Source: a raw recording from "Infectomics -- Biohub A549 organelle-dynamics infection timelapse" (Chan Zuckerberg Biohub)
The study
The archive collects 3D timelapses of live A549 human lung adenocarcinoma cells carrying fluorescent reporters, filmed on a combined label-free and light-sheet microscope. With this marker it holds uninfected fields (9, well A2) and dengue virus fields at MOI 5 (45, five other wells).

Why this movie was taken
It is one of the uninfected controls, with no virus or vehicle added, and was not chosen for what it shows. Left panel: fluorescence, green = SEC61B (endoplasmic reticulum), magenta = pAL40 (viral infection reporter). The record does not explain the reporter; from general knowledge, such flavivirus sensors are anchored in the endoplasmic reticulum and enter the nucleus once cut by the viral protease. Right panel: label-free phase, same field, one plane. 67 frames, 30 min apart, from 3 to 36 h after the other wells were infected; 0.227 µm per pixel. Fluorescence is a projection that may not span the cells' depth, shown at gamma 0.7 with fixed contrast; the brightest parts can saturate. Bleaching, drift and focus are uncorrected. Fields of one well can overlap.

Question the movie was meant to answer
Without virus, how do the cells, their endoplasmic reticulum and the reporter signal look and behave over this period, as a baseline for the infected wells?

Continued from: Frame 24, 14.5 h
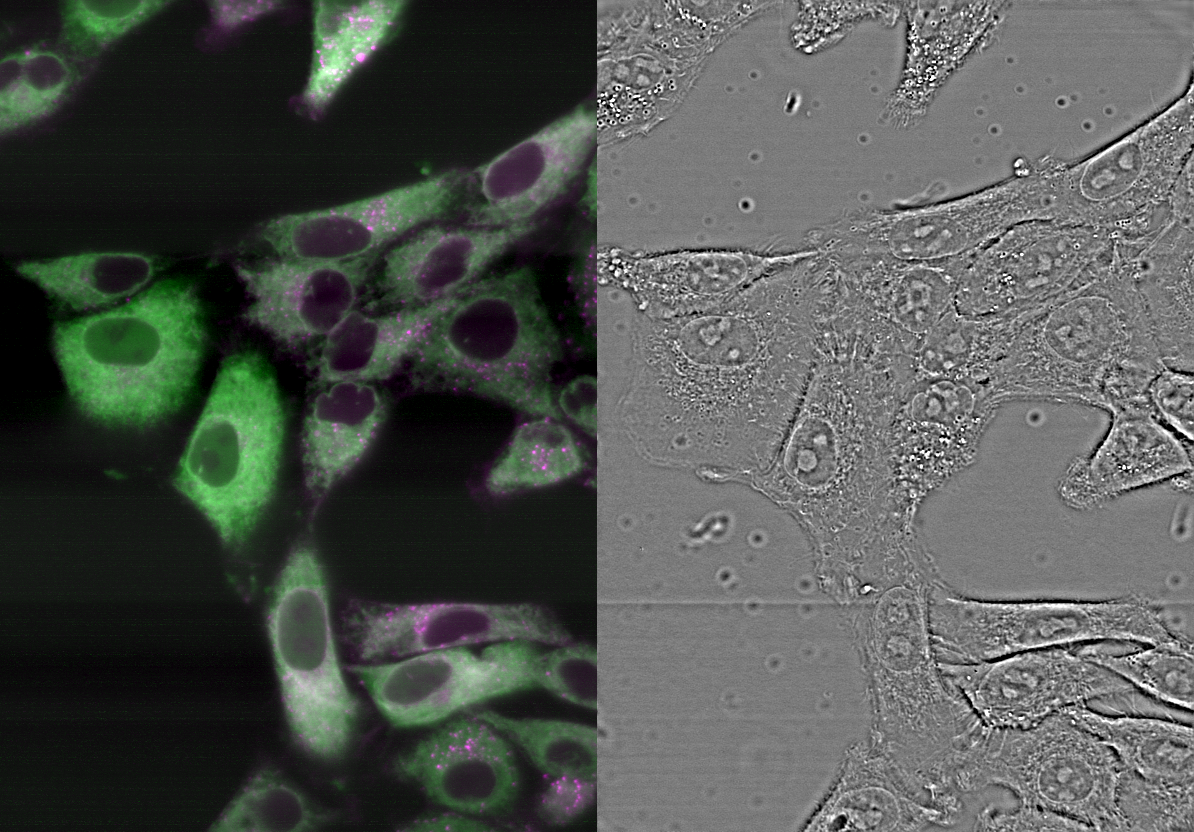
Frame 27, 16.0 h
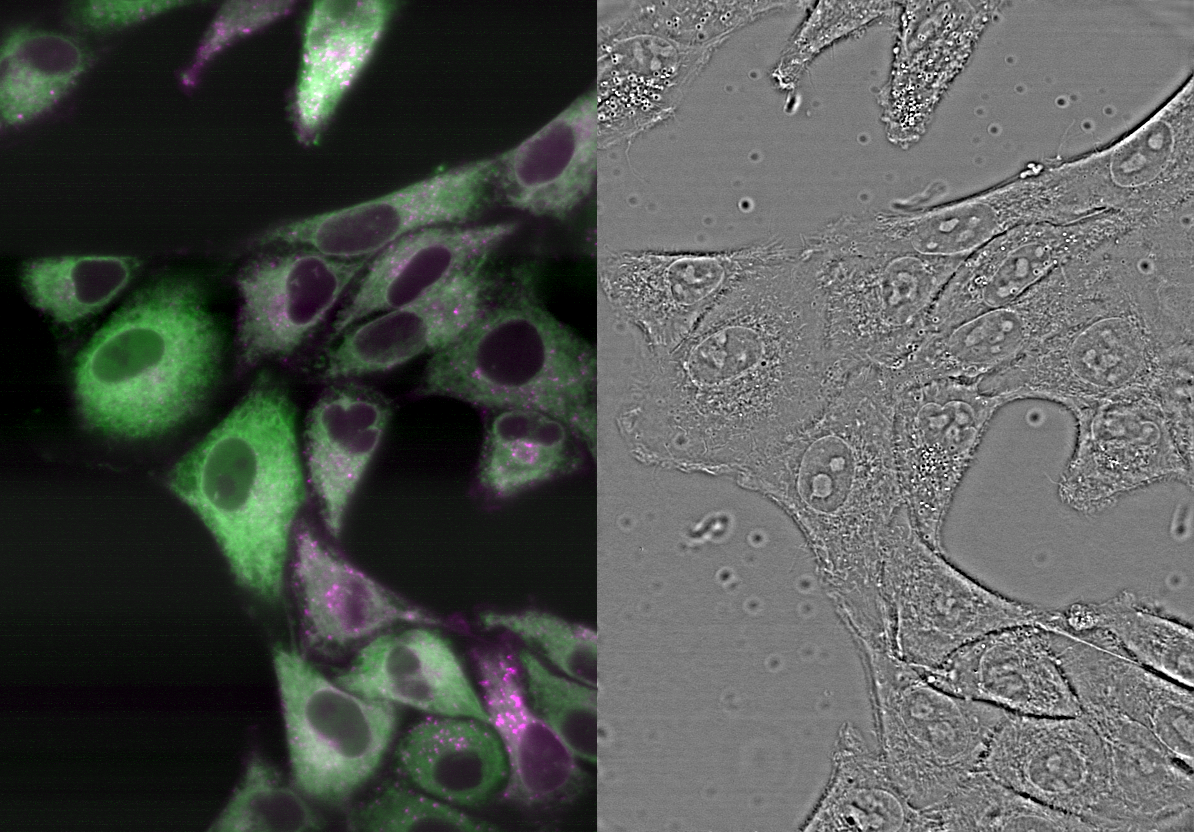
The uninfected island closes ranks by migration, with no clear division in this interval. The reporter-rich cell beside the long cell draws in its far side by 15.0 h, then crawls along its neighbour to reach the wedging cell's tail by 16.0 h, trailing a thin process. The long cell meanwhile retracts its upper process and broadens, leaving fine strands, probably retraction fibres.

Nuclear shape keeps fluctuating. The wedging cell's nucleus is smoother at 15.5 h, then deeply lobed by 16.0 h. In the compacting broad cell, SEC61B veils the nucleus at 15.5 h and crosses it by 16.0 h; without rounding or separating daughters, a fold or overlying ER is likelier than mitosis. Near the gap, reporter puncta sit in the concavity of another lobed nucleus, consistent with organelles clustered around a centrosome.

A newly arrived, strongly reporter-positive cell at lower right shows clearer diffuse signal over its nucleus. Without virus, this probably reflects high expression, leak or out-of-focus light, so activation should be judged against each cell's cytoplasm.

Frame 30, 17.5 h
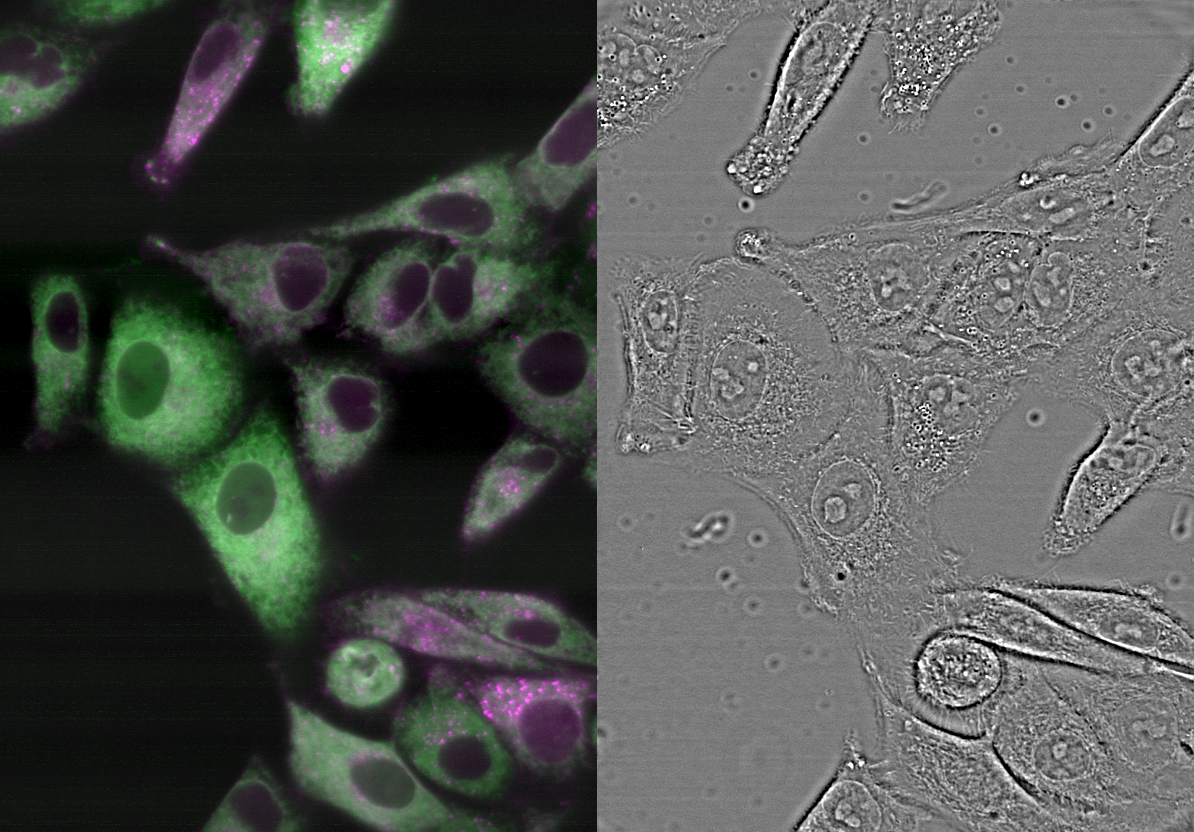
A further uninfected cell enters mitosis. The compacting cell beneath the reporter-rich crawler still has one ER-rimmed nucleus at 16.5 and 17.0 h as it draws in its processes. By 17.5 h it is a sphere, ringed by a bright halo in phase, with an irregular ER-free zone, probably condensed chromosomes. That order supports the earlier reading of the 16.0 h line as a fold or overlying ER.

Neighbours meanwhile exchange contacts. The crawler slides off the long cell after 16.5 h and lies parallel to the cell on its right by 17.5 h. The wedging cell pulls in its tail and compacts by 17.0 h; its nucleus goes from deeply lobed to a single notch, more evidence that lobing tracks tension. The cell at the island's upper edge shifts along it, trailing a thin ER-containing process.

At 17.0 h the two brightest-ER cells each show an ER-poor spot matching a dark phase spot, perhaps a vacuole. The reporter stays mainly punctate; no nucleus fills strongly.

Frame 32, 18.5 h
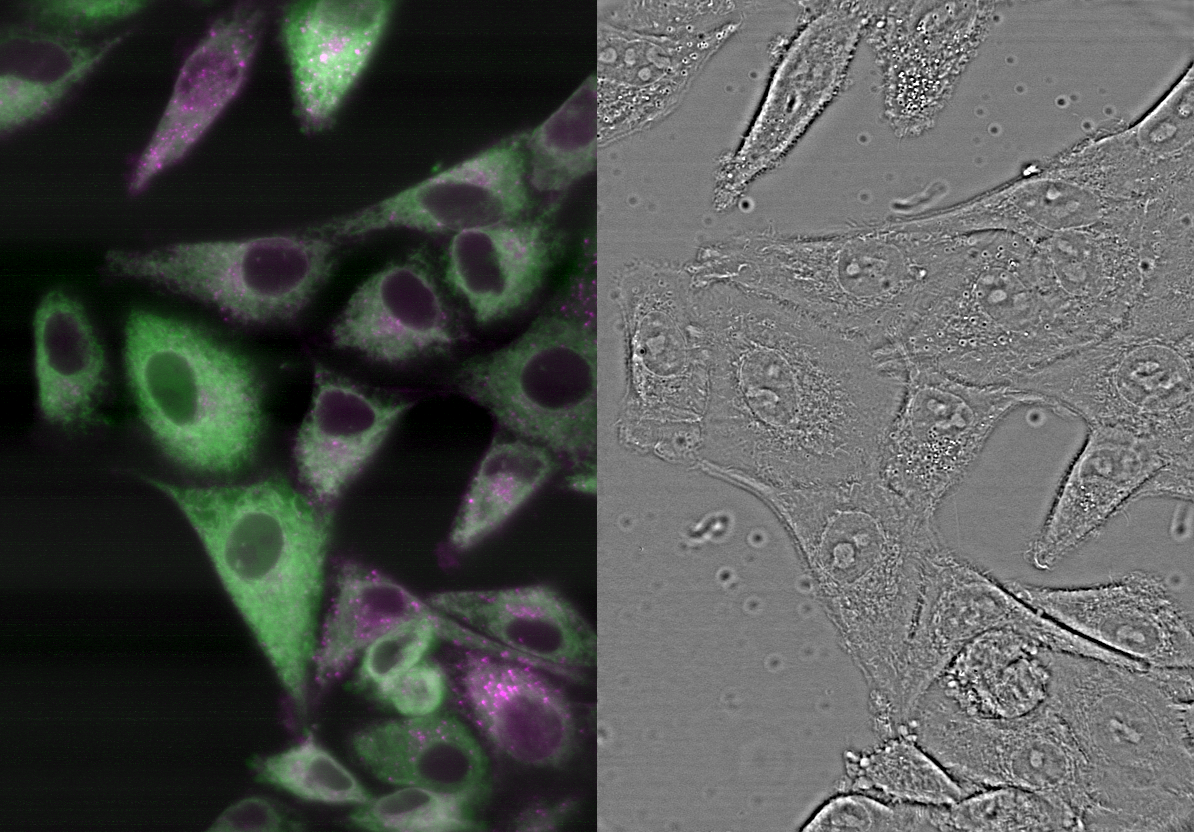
Two more uninfected cells divide close together, so mitosis remains frequent. They are the two members of the early compact pair, and dividing within about 30 min of each other fits the guess that they were sisters without proving it. The pair's lower cell, the sphere beneath the crawler, resolves into two bodies by 18.0 h, when phase shows a lumpy, bubbled surface, probably the cortical blebbing that often accompanies cytokinesis. By 18.5 h its daughters lie pressed together, SEC61B wrapping both, the upper nucleus more clearly outlined. The pair's other, now broad cell still has an ER-rimmed nucleus at 17.5 h, is a sphere without one at 18.0 h, and is two daughters with outlined nuclei by 18.5 h, so its ER and nuclear envelope are remodelled within about an hour.

The wedging cell's nucleus loses its notch as the cell extends a process across the gap, again suggesting that its shape follows mechanical load. The lower of the two brightest-ER cells stretches into a taut triangle; its ER-poor spot, still present at 18.0 h, is gone by 18.5 h.

In the slender cell at the top, reporter and SEC61B both veil the nucleus at 18.5 h, so overlying cytoplasm is likelier than activation. No other nucleus fills.

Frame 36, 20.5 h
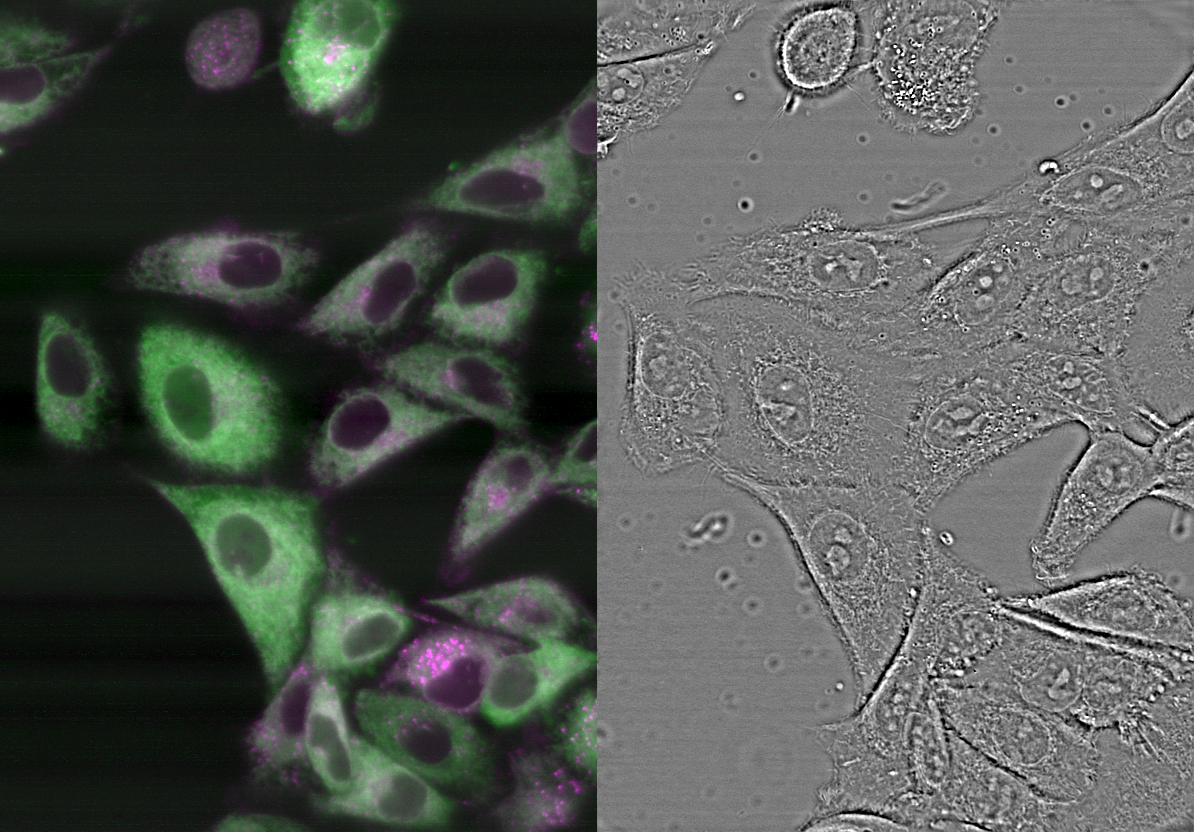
Another uninfected cell divides, while recent daughters spread and disperse through the island. The broad cell at the right still has an outlined nucleus at 19.0 h, is rounded with an ER-free central zone at 19.5 h, and has separated into two daughters by 20.0 h. One is already flattening beside the wedging cell.

The pressed-together daughters part by 19.0 h. Both have SEC61B-rimmed nuclei, so the lower one's nuclear outline is now also clear. It crosses to the far side of the reporter-rich cell by 20.5 h, while its sister and the crawler move along the triangular cell, so sisters need not stay neighbours.

The slender upper cell draws in its tail, becomes star-shaped at 20.0 h and is a sphere with scattered reporter puncta at 20.5 h. It has probably entered mitosis, though detachment is possible.

The reporter-rich cell's puncta gather densely beside its nucleus, which stays dimmer than that cluster; again, no activation.

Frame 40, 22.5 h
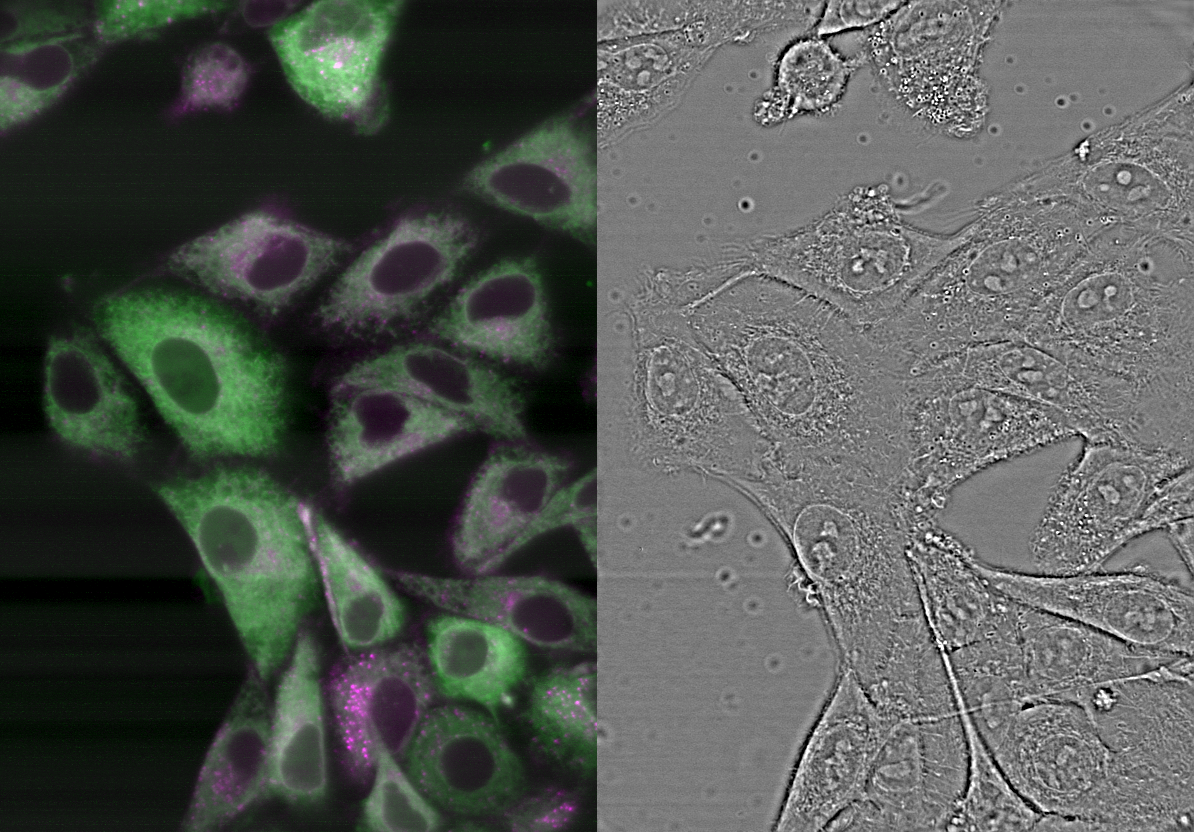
The rounded cell at the top was in mitosis, not detaching: by 21.0 h it has become two lumpy bodies. One daughter flattens against the upper border by 22.5 h, while its sister stays round with a blebbed lobe. Sisters can therefore differ in how quickly they re-adhere, and slow spreading with blebbing is no sign of infection here.

Near the triangular cell, a cell below draws out a long process containing SEC61B and reporter. As its body moves away, the process persists to 22.5 h as a taut strand along the compact sister, probably an anchored trailing tail. Phase shows bubbles around that sister at 21.5 and 22.0 h that are mostly gone by 22.5 h, suggesting transient blebbing during contraction.

Beside the gap, an oval nucleus becomes notched at 21.5 h and lobed at 22.5 h on the side its neighbour lies against, consistent with mechanical load. The reporter-rich cell's puncta spread along its nucleus without filling it.

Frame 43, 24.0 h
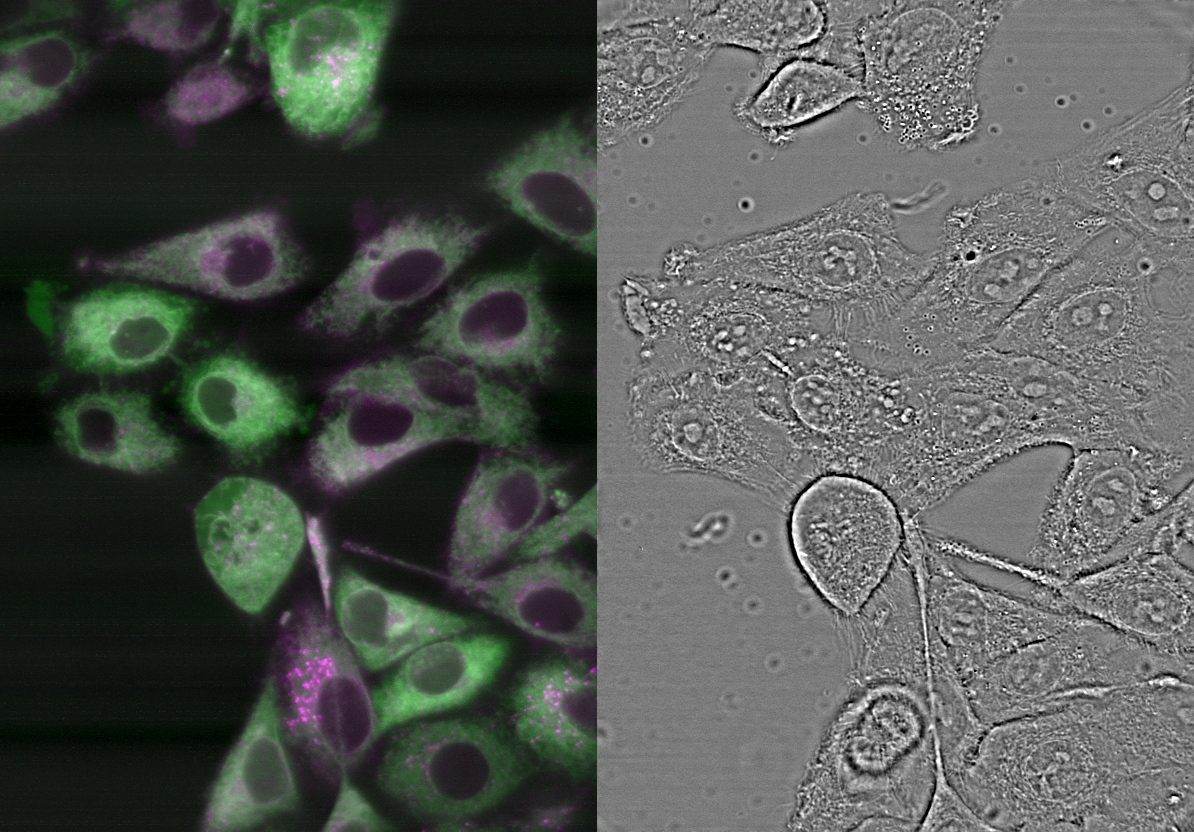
The two brightest-ER cells, neighbours in contact since the start, enter mitosis within about an hour of each other, which fits sisters but does not prove it. The upper one goes from flat with a smooth oval nucleus at 22.5 h to contracted on retraction fibres at 23.0 h. SEC61B then lines an irregular ER-free zone, probably envelope-derived membrane around condensing chromosomes. It is two compact daughters by 23.5 h, and both are flattening with rimmed nuclei by 24.0 h, one indented beside dense ER. The lower cell still has an outlined nucleus at 23.5 h but is rounded at 24.0 h, with scattered reporter puncta.

The blebbing sister at the top becomes spindle-shaped as it re-adheres, so its delay was recoverable. A process reaching across the gap thins as its cell withdraws. The reporter-rich cell extends upward. A faint line crossing its nucleus coincides with the taut strand in phase, which flares into a cell below, so it is more likely an overlying process than a fold. No nucleus fills.

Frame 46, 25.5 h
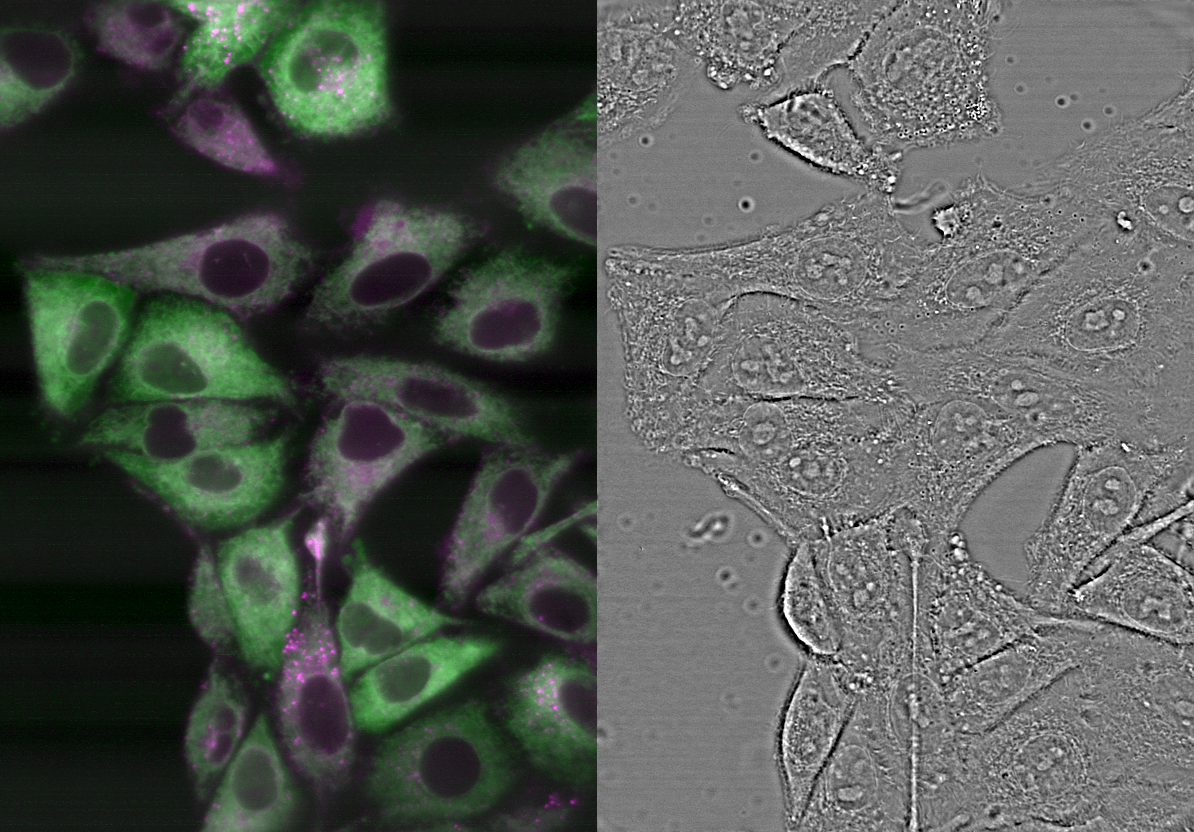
The second of the bright-ER neighbours completes mitosis, and its daughters help close the island into a continuous sheet. It is a sphere at 24.5 h, with only small ER-poor patches at its centre, and two daughters by 25.0 h. The upper daughter's nucleus is already clearly rimmed by SEC61B, while the lower one's is still hazy. By 25.5 h both have flattened, as have its presumed sister's daughters, whose indented nucleus becomes a smooth oval by 25.0 h.

Beside the reporter-rich cell, two small round cells with nuclei appear at 24.5 h, where phase had shown a rounded cell at 24.0 h. They are probably its daughters, the parent having sat above the imaged fluorescence depth; both then elongate along the island's edge.

The dimmer cell squeezed between the new daughters develops a bilobed nucleus by 25.5 h, again consistent with mechanical load. The taut strand across the reporter-rich cell swells at its tip into a knob rich in SEC61B and reporter, probably membrane collecting in a tail its cell can no longer pull in. No nucleus fills with reporter.

